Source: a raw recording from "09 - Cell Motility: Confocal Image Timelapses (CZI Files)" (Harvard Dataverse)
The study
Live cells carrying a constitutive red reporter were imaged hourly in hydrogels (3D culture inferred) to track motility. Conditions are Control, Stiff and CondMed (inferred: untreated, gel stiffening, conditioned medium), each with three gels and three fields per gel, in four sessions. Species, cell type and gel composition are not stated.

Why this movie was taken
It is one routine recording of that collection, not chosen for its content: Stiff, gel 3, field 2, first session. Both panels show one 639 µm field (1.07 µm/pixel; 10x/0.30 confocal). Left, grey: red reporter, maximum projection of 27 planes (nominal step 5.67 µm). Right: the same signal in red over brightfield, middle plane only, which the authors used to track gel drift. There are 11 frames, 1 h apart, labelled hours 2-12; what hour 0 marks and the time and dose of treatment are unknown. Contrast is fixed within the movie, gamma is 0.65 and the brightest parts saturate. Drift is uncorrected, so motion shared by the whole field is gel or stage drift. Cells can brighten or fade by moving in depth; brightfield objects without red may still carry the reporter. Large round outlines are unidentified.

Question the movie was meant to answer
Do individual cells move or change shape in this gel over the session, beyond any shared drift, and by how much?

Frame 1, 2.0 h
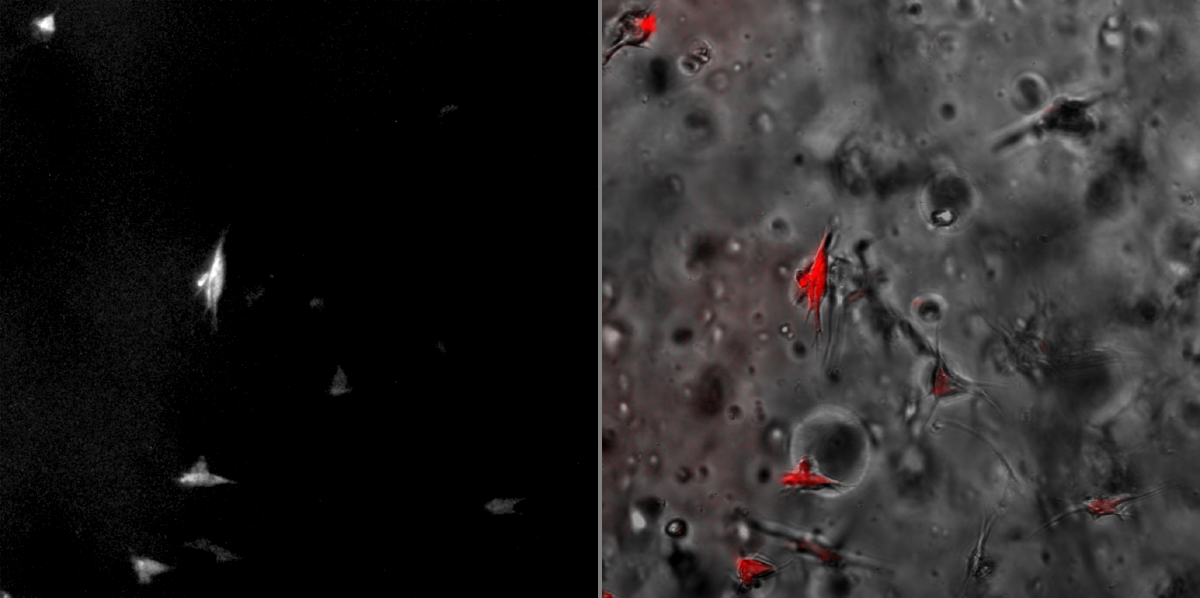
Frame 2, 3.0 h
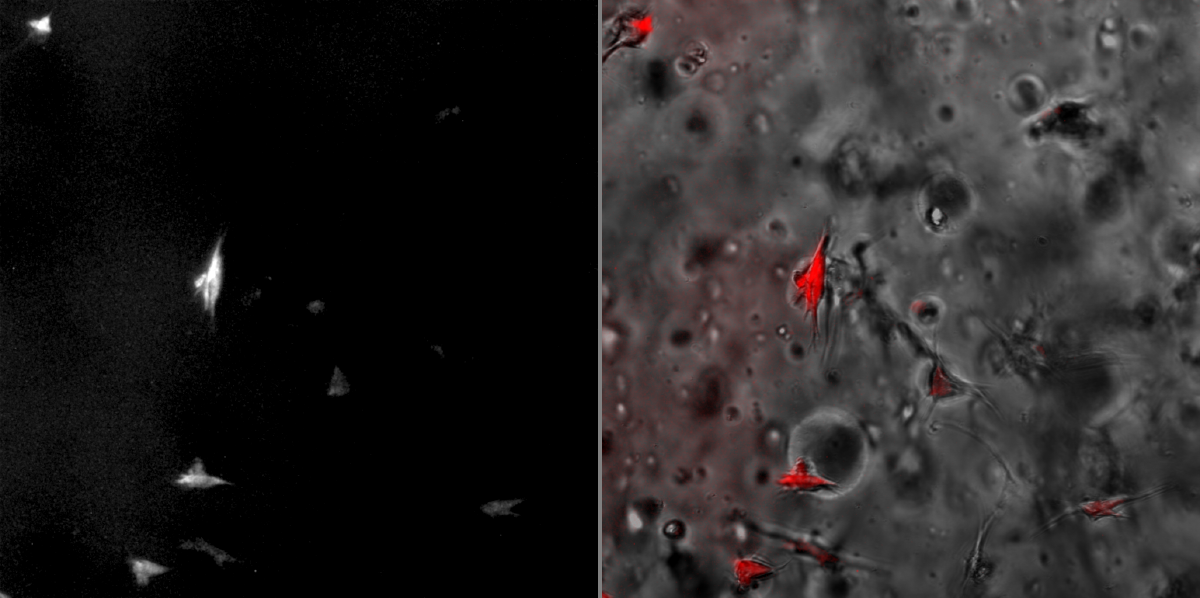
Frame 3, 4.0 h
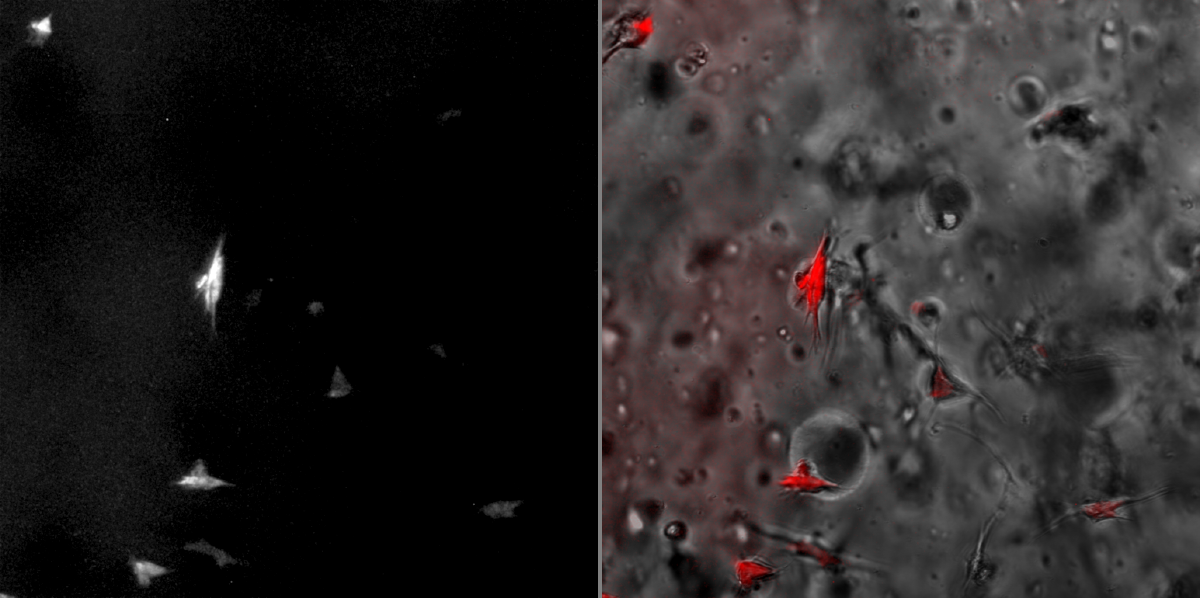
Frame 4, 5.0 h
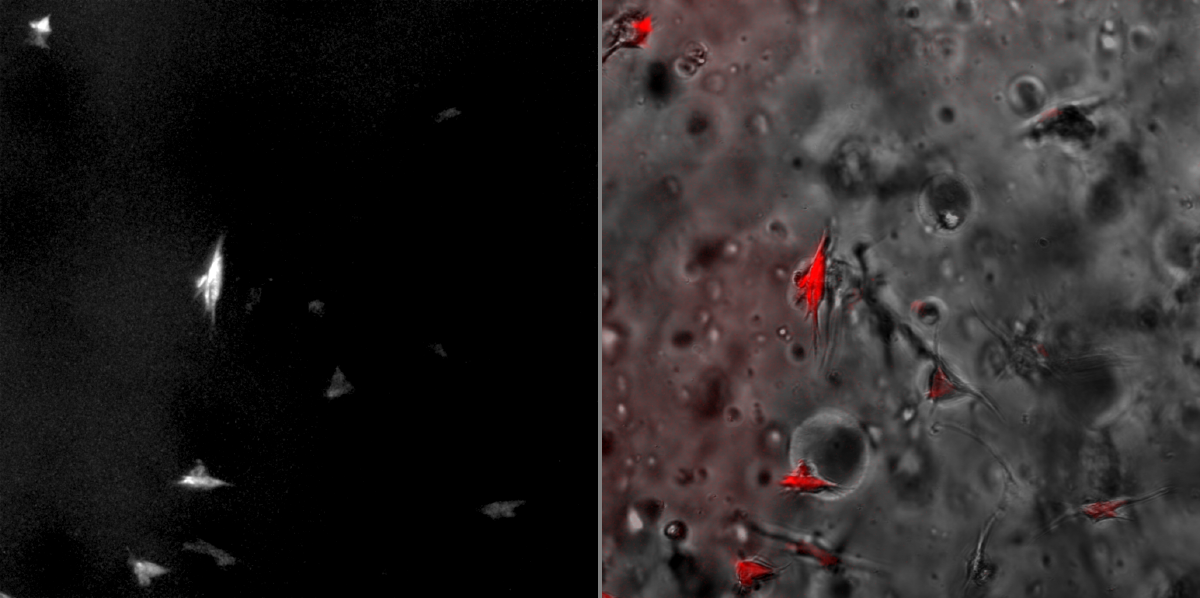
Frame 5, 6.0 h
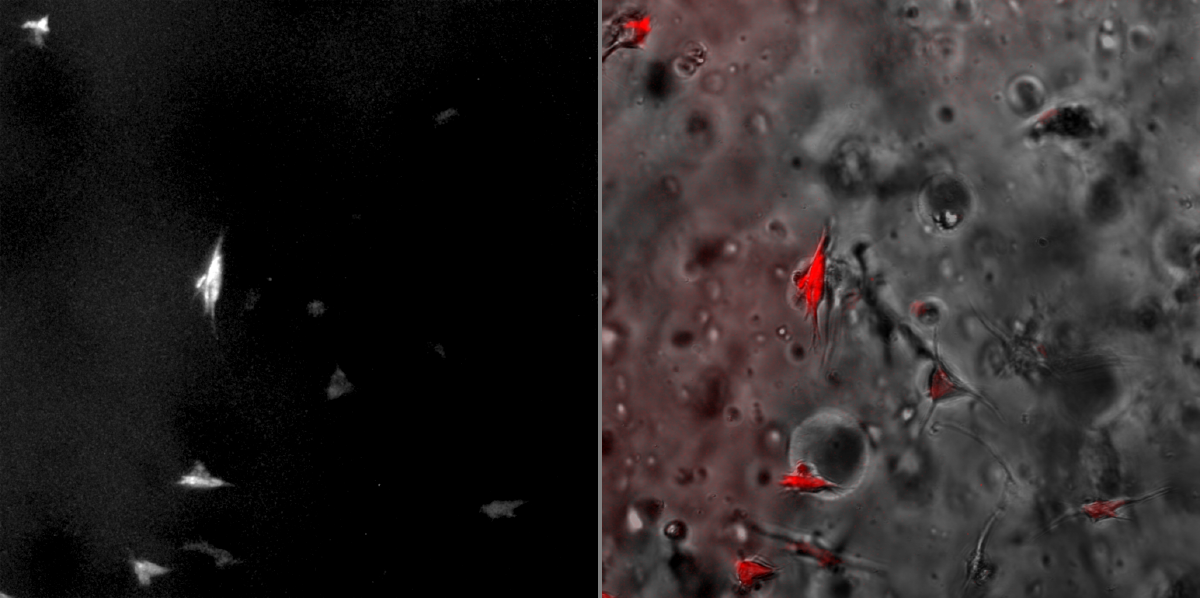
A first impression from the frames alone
One cell repeatedly extends and withdraws opposite tapers without moving its body. Seen in frames: the span falls from about 135 to 70 µm by 3 h. The upper right taper is present at 5, 9, 10 and 12 h and the left one at 7-11 h. Both coexist at 9-10 h, so this is not a strict two-state switch. The body stays in place and the neighbouring round object stays sharp. Inference: polarity keeps being reset without a stable front, or adhesions keep failing at each end. The cell would then be mechanically active but stalled, which centroid tracking would score as inactive.

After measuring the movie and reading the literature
A cell's end arms repeatedly come and go
In one focal plane, one cell's long thin arms appeared and disappeared several times at both ends over ten hours while the dark body between them stayed within about 4 micrometres; this most likely is arms growing and shrinking on the spot, which is already described for cells in 3D matrices.

Two tests that the claim needs cannot be run: process length in 3D, because brightfield is one plane and red is absent from the processes; and whether the dark mass and the red spindle are one cell.

What is seen, in one cell, is clear. With the neighbouring round object as reference, the left process reads about 59 µm at 2 h, 21 µm at 3 h, 13-25 µm until 6 h, 29-40 µm from 7 to 11 h, and 12 µm at 12 h. The value at 10 h depends on the threshold. The right process is present at 2, 5, 9, 10 and 12 h and weak or absent otherwise. That makes 2 large losses on the left and 3 on the right. The dark mass between them stays within about 4 µm. Focus is steady, and 9 of 9 other processes in the field, measured the same way, change by at most 0.37 log2 units per hour against 2.24 and 1.17 here.

Active extension and retraction on the spot is the best reading, about 75%. At 12 h the left process is lost from its base, which argues against a simple tilt out of plane. Against it stand the single plane, a change of taper angle and a faint residual smudge on the left path. So the single-plane excerpt could still have produced part of the effect. Red covers only a thin patch on the edge of the dark mass, so 'the body stays' may describe debris or a neighbour. Polarity reset, adhesion failure and 'stalled' are untested. The ends show no detectable coupling (rho about 0, n = 11), which is weak evidence either way.

In 5 other movies, one Stiff process grew past about 100 µm and was gone an hour later, and one Control cell gained a process late. Of 11 processes measured there, 1 exceeded 1 log2 unit per hour, and it was chosen because the change had been seen. Cycling at both ends was seen in 0 of 5. No condition effect can be claimed.

The record does not mention protrusions, and no source paper was found. The biology is established. Fibroblasts in 3D collagen continuously retract and form protrusions while rarely translocating (PMC2764386). Cycles at both ends of motile and non-motile cells are also published, on a scale of minutes (PMC9395190). What is left as new is the setting, in one cell. The practical use is a reminder that centroid tracks can miss shape activity.

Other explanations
(1) Processes swing in and out of the single brightfield plane at constant 3D length: about 20%. For: single plane, change of angle, residual smudge. Against: base lost too at 12 h, neighbouring focus steady, 9 of 9 other processes steady. The decisive test cannot be run here.
(2) Shared focus, drift, display or splicing artefact: under 5%. Focus flat, drift corrected, other processes steady with the same measure.
(3) Separate complication, compatible with the best explanation, about 25%: the dark mass is debris or a second cell and the live cell lies along its edge. For: red only on the upper left edge and moving a few px. Then 'the body stays in place' describes the mass, not the cell.
(4) Alternation or antagonistic coupling of the ends: came out against, rho about 0, n = 11; low power.

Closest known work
PMC2764386 (opened; Dahlmann-Noor 2007), the nearest: ocular fibroblasts inside 3D collagen. 'Existing protrusions were continuously retracted, whilst new processes formed', and migration was rare (0 of 8 cells in 16 h; 1 of 32 in 4 h). Called 'on the spot' protrusive activity and measured by area differencing. Same: repeated extension and retraction without translocation. Differs: collagen, known cell type, 10-20 min sampling, full z-stacks, traction measured. Left as new here: only the setting, in 1 cell.
PMC9395190 (opened at selected passages; eLife 2022): cycles of protrusion and retraction at both ends in 3D, with motile and non-motile cells compared by the time lag between front and back. Same: both-end activity without motion. Differs: cell-derived matrix, periods of about 8 min and amplitudes of about 2.5 µm, which the hourly series here cannot test.
PMC10881163 (abstract opening only): transient leading protrusions and abrupt tail retractions in fibroblasts; those cells migrate.
PMC4589685 (abstract opening only): matrix alignment and protrusion direction; not the same event.

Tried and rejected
Red maximum projection as a depth-independent length: no signal along the taper even when longest, so it neither supports nor refutes. Alternation of ends: not found. Focus jump at 3 or 12 h: not found. Body phase correlation (up to about 6 px offset) set aside for the dark-mass centroid (up to about 4 px) because outline changes affect it. Link to stiffening: not testable with 1 cell and single events elsewhere. First registration script failed on an argument, rerun in a check. Searches for synthetic-hydrogel precedents gave nothing closer than the collagen work.

